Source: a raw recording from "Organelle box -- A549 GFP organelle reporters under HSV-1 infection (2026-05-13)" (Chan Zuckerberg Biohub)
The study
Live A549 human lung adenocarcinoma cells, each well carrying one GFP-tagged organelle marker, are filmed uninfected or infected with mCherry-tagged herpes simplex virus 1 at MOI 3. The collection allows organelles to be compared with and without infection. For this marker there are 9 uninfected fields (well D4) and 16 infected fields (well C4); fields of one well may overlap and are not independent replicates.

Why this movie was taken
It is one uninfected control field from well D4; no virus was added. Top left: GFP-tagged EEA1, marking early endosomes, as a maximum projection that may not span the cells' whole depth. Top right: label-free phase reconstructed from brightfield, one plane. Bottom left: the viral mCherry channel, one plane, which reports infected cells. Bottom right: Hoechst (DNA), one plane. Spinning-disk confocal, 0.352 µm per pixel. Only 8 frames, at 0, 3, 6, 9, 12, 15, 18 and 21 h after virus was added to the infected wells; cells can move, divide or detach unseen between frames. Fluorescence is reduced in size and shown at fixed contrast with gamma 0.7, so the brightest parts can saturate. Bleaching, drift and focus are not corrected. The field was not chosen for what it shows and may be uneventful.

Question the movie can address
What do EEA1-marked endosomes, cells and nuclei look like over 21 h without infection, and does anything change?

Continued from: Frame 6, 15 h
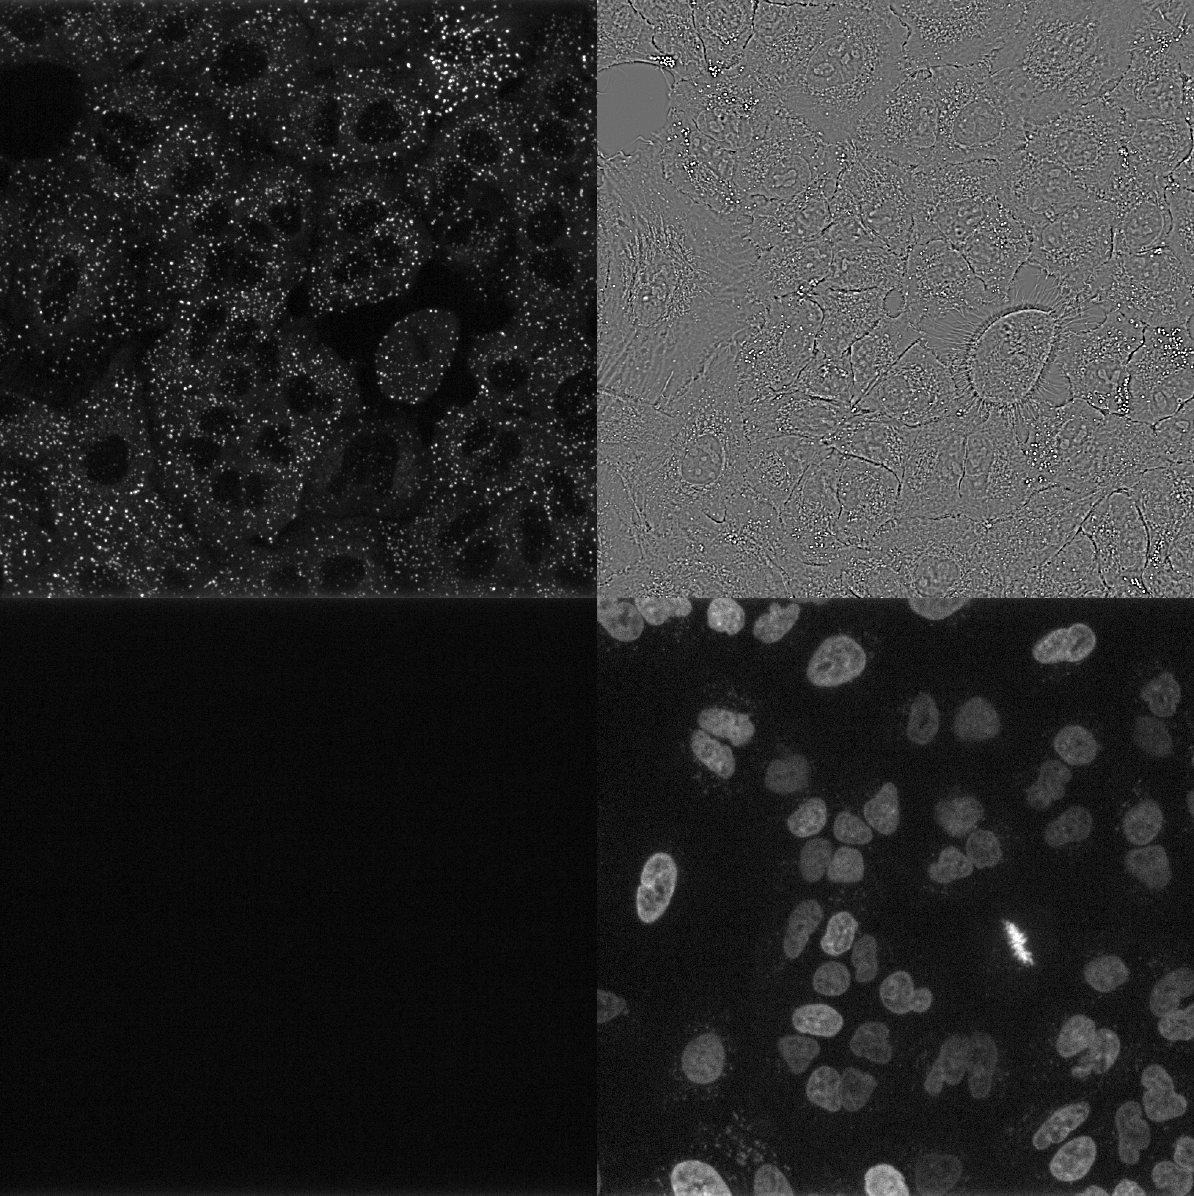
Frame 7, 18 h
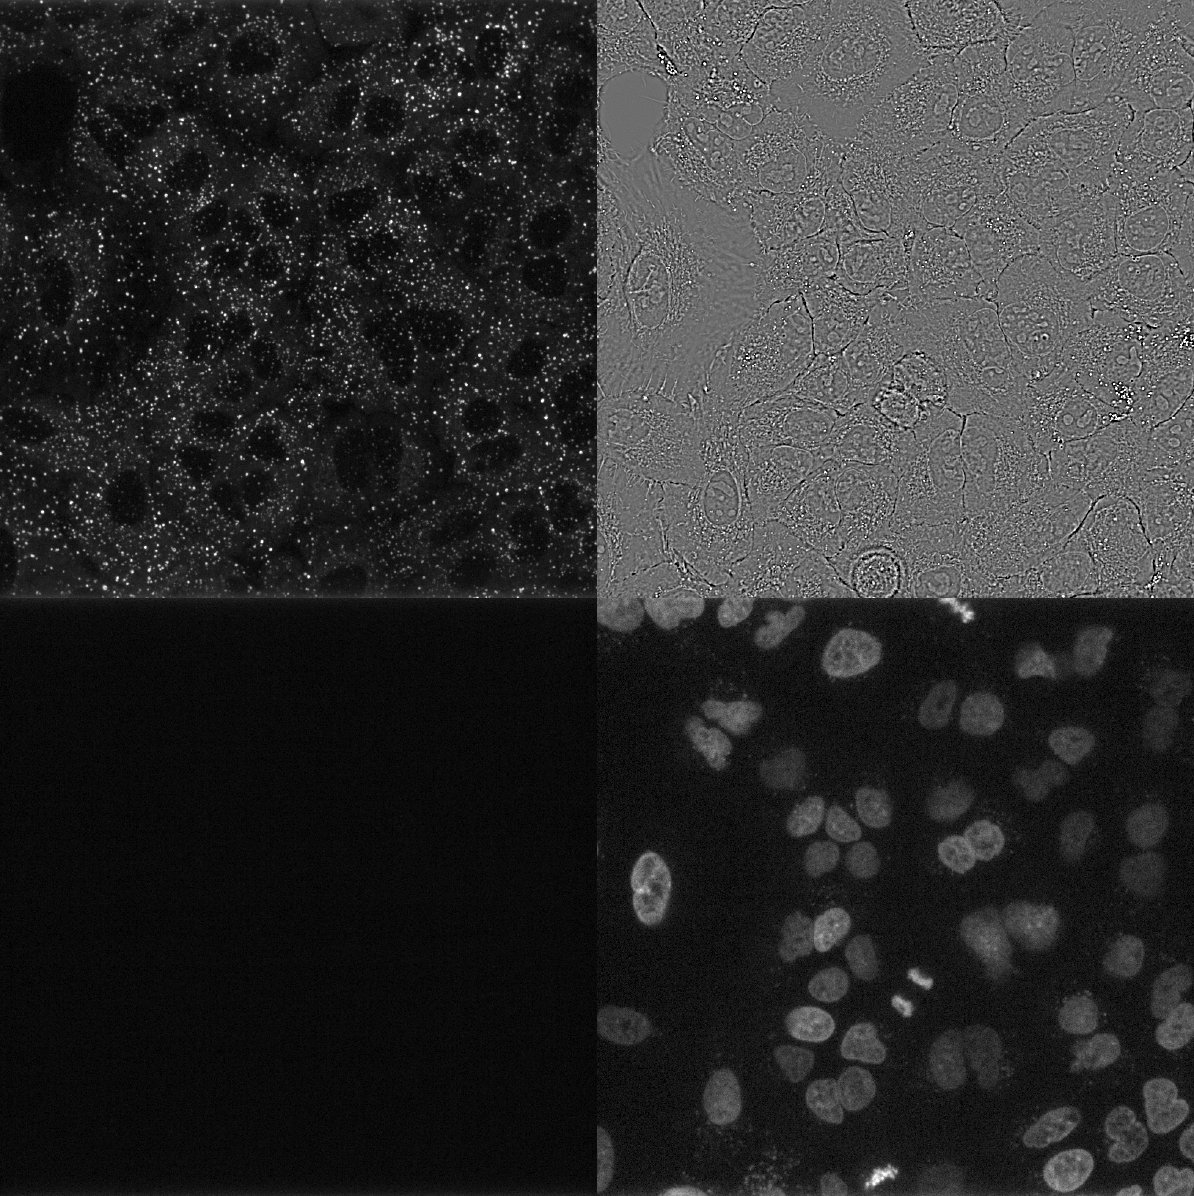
The older binucleate cell has probably divided in two. Two adjacent nuclei with a border between their cells now replace its metaphase plate. Each covers nearly 300 µm² or more, against a median near 190 µm² here, which fits doubled genomes, though both are slightly defocused and DNA content was not measured. A dim, defocused extra DNA body lies against one of them. It could be a lobe, a micronucleus from missegregated chromosomes or a neighbour's nucleus, so a perfectly clean bipolar division is not shown. The daughters have respread and closed the gaps opened by rounding.

Just below, the cell whose nucleus carried a small attached lobe is now in late division: two compact chromatin masses lie in two touching, rounded cells. It descends from one of the two daughters finishing mitosis at 0 h, so its cell cycle took about 18 h, and the lobe did not prevent mitosis. Two more cells, at the upper and lower edges, have reached metaphase; EEA1 puncta within them are faint.

In the upper-right cell, two separated nuclei replace the bilobed one and the dense EEA1 cluster has loosened, so that clustering was transient; the cell may have divided unseen. The low-EEA1 daughters' nuclei have drawn apart on either side of their border. Other endosomes remain scattered, and mCherry blank.

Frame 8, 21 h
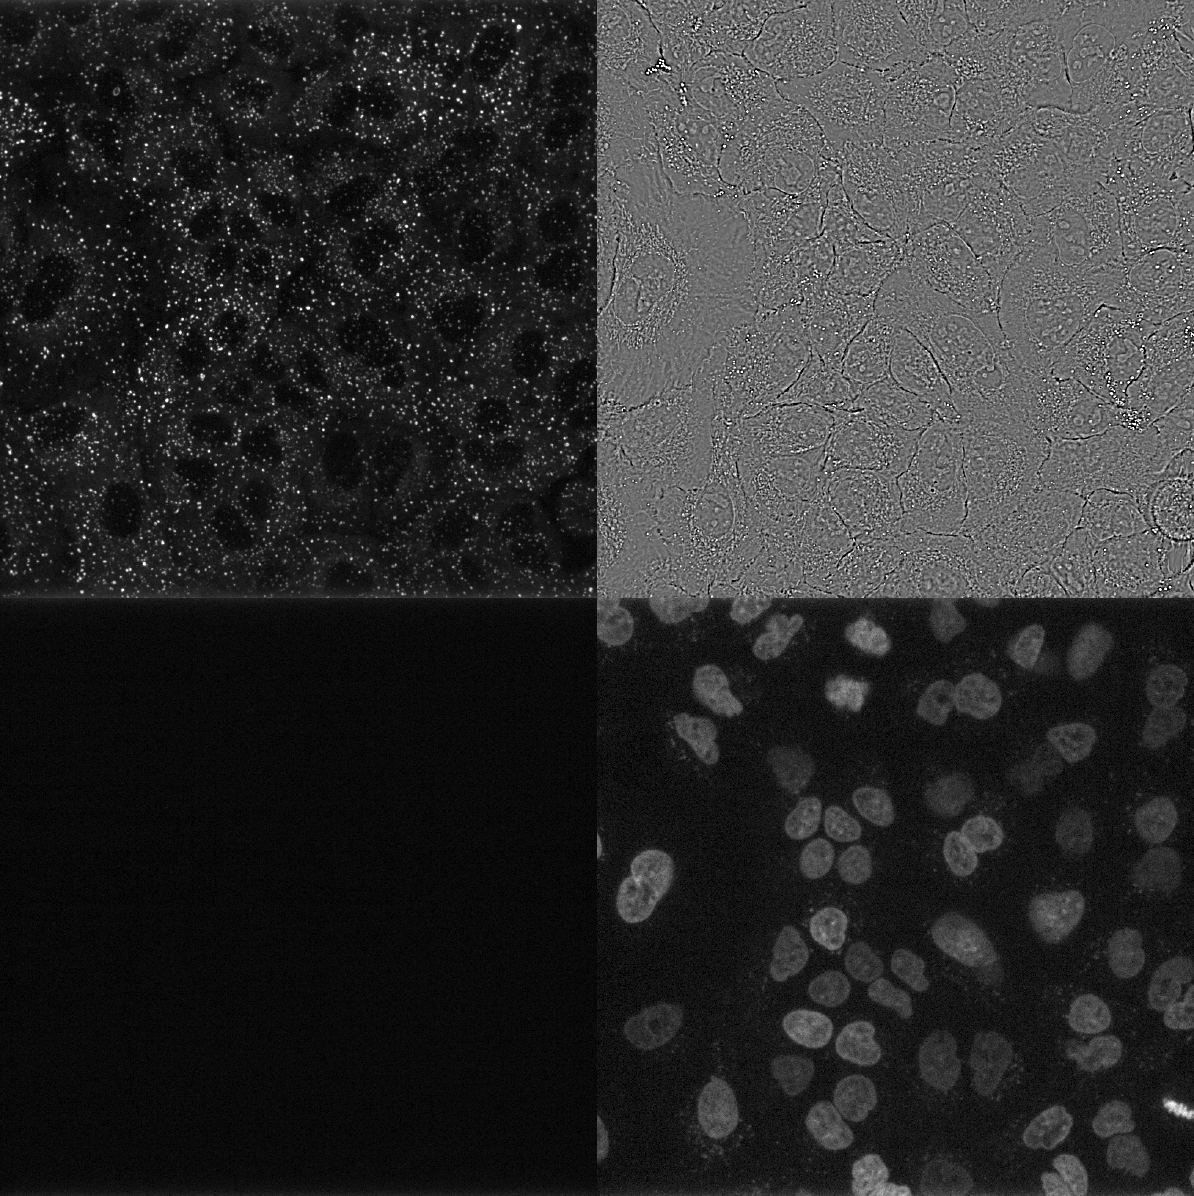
The culture ends the movie still dividing in a nearly sealed sheet. The late-division pair has decondensed into two small, lobed nuclei in respread cells. The large nucleus near the upper edge has given way to two bright, irregular nuclei with a border between their cells, as expected soon after mitosis. Both 18 h metaphase cells have probably divided too, while another at the right margin has rounded up around a metaphase plate, its EEA1 haze holding few distinct puncta.

The two large nuclei from the binucleate cell have moved well apart, supporting completed cytokinesis. The dim extra DNA body still lies beside one of them and excludes EEA1 from its own small, round space, so it may be a small separate nucleus, perhaps holding missegregated chromosomes, although a neighbour's nucleus is not excluded. The low-EEA1 sisters' nuclei are now fully separate on either side of their border, confirming that their division succeeded.

Cells have covered the upper-left gap, bringing EEA1 puncta into it. One EEA1 ring about 3 µm across, over an upper-left nucleus, may be an enlarged endosome. Otherwise, early endosomes remain scattered after 21 h of growth and division, and mCherry stays blank, with no sign of infection.

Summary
EEA1 is recruited to early endosomes by Rab5 and PI3P, where it tethers incoming vesicles for fusion. In these uninfected A549 cells that compartment persisted while the culture multiplied and spread. From 0 to 6 h, mitotic cells rounded, divided and produced small, often lobed nuclei, some of which later became smoother. By 12 h, many single nuclei had been replaced by pairs, although most of these divisions fell between frames. One daughter finishing mitosis at 0 h kept a lobed nucleus through interphase and was dividing again at 18 h, a cycle of about 18 h. Spreading, migration and respreading raised the covered area from about 77% to 99%. Roughly 40 nuclei became just over 60, but cells also crossed the field edge.

At 15 h a binucleate cell formed one metaphase plate; at 18 h two large nuclei replaced it, with a small extra DNA body beside one, and by 21 h they had separated. A low-EEA1 pair whose nuclei overlapped from 9 to 15 h kept a border between them, so that division succeeded. EEA1 puncta also remained in mitotic cells, though they were faint in those at 18–21 h.

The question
Without infection, early endosomes are numerous, mostly separate puncta scattered through the cytoplasm, with brightness differing between cells. Their detected density stays near 90 per 1000 µm² of covered area from 0 to 21 h, apart from a transient cluster over a nucleus at the upper right (12–15 h). The haze falls by about a quarter over the first 9 h and then changes little; cell spreading or bleaching could explain that. Cell and nuclear number clearly rise, cells become more crowded, and many nuclei are small or lobed. mCherry stays at background throughout.

The movie answers the question clearly for proliferation (0, 6, 12, 21 h) and only partly for endosomes: 3 h sampling and projection hide their trafficking, fusion and exact number. It is one field of one well.

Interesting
1. The binucleate cell's two genomes apparently shared one spindle (12, 15, 21 h). This could convert binucleate cells into mononucleate cells with doubled genomes, but the extra DNA body beside one daughter (18–21 h) may be a product of missegregation. I am fairly confident of the sequence, less of ploidy or the body's origin. Film centrosomes and chromatin every few minutes, and measure integrated DNA in z-stacks.

2. A thin DNA strand between two lower-right nuclei at 0 h was seen again at 6, 9 and 12 h, crossing between two interphase cells, while one nucleus stayed clumped. It is probably a long-lived chromatin bridge; its absence at 3 h may be focus, and its fate after 12 h is unclear. In other human cells bridges persist for hours before nucleases or tension break them [PMC8699595]. Film tagged histone in z-stacks with an envelope-rupture reporter, and stain for DNA damage.

3. Faint Hoechst specks lie outside some nuclei, most clearly at 12–21 h. They could be dye in lysosomes, mitochondrial DNA, chromatin fragments or mycoplasma. I am moderately sure the clumped ones are real, unsure of their identity. Co-stain for lysosomes, mitochondria and cGAS, and run mycoplasma PCR.

